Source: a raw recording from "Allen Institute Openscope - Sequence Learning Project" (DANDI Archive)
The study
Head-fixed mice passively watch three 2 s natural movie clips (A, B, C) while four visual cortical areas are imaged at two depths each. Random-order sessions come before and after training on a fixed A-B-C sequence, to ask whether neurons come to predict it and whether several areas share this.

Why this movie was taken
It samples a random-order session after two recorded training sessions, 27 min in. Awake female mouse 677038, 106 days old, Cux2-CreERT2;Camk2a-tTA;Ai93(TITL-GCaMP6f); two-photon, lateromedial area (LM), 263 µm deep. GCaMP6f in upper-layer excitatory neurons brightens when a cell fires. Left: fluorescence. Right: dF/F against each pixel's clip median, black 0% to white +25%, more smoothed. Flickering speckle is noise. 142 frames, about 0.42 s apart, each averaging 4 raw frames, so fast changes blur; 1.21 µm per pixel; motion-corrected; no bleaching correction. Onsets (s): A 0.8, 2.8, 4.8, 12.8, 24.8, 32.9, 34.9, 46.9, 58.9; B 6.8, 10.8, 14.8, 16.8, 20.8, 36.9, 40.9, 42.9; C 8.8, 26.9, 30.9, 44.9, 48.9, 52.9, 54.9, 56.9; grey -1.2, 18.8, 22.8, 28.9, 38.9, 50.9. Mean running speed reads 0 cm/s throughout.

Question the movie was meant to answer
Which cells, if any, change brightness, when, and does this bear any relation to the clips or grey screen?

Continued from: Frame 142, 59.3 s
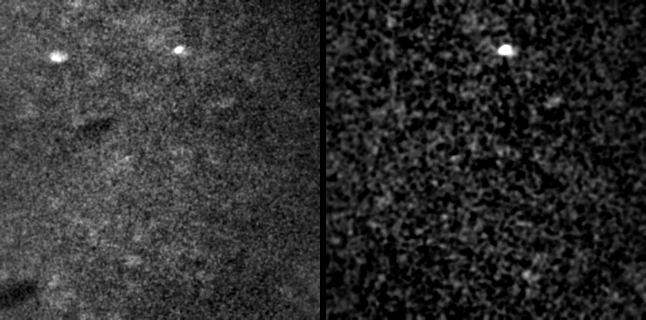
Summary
Upper-layer excitatory neurons in LM combine visual input with feedback and local inhibition. When they spike, calcium enters and GCaMP6f brightens, then dims as calcium clears. Here activity was sparse, passing between single cells without a sustained population response. A neuron beside the lower gap was active in grey at 0.0 s and cleared around A's onset. One cell fired early in the first two As (1.3 and 3.4 s), weakly early in a B (15.1 s), and strongly early in the final A (59.3 s). The neuron beside the persistently bright cell peaked just after a C-to-B change (11.3 s) and again during C (46.2 s). Two separated neurons fired together late in B (22.3 s), and one of them fired alone late in the next B (38.7 s). A source at the tissue edge rose in B, in C and across a C-to-A change (7.1, 31.5, 46.7 s). Two other somata fired as C ended (50.9 s), one again at 55.1 s. Another neuron was active in grey (52.1 s) and then in successive Cs (53.8 and 55.5 s, weakly near 58 s). Meanwhile the whole field brightened in every B and usually fell late in each clip.

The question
The movie answers this partly. It clearly shows a few cells changing brightness, as compact transients lasting about a second. It does not show a reliable link between any cell and a clip. Three candidates remain. One cell was clearly active in the first 0.6 s of three of nine As, but also weakly in a B. One fired late in two of eight Bs. One was active in the last three Cs, but it also rose in the grey just before them and was silent in an earlier C. With many cells compared, chance could produce each of these. Grey evoked no consistent response. Silence here does not mean no spikes: in this mouse line, single spikes were detected only about 40% of the time even at high resolution (PMC8060029). The field-wide signal followed content in all eight Bs, but it is mostly not neural. With eight or nine presentations per clip and no matched pre-training comparison, prediction cannot be judged.

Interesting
The field-wide rise in B is most probably stray screen light. Averaged over the clips, B exceeded A by almost the same amount in dim tissue, bright tissue and the upper gap, whereas calcium in neuropil should add more where there is more sensor. The rise in B recurs in other recordings, including another mouse and area where dim tissue gained at least as much as bright. Smaller changes in grey scaled with tissue brightness, so focus or neuropil adds to it. Recording with the laser off, then with the screen shielded, would settle this.

The cells that fired together at 22.3 s are not those that did so at 50.9 s, and one member of each pair later fired without its partner. That argues against fixed ensembles, though shared input at those moments remains possible. Comparing coincidences with shuffled spike times over the full session would test this.

One neuron stayed bright for a minute, with small extra rises late in two Bs (18 and 38 s) and a clearer one as a C ended (50.9 s). It probably still responds to calcium, so high sensor expression seems likelier than a dead or saturated cell, but this is a guess. Its full-session trace, a structural marker and imaging on later days would help.

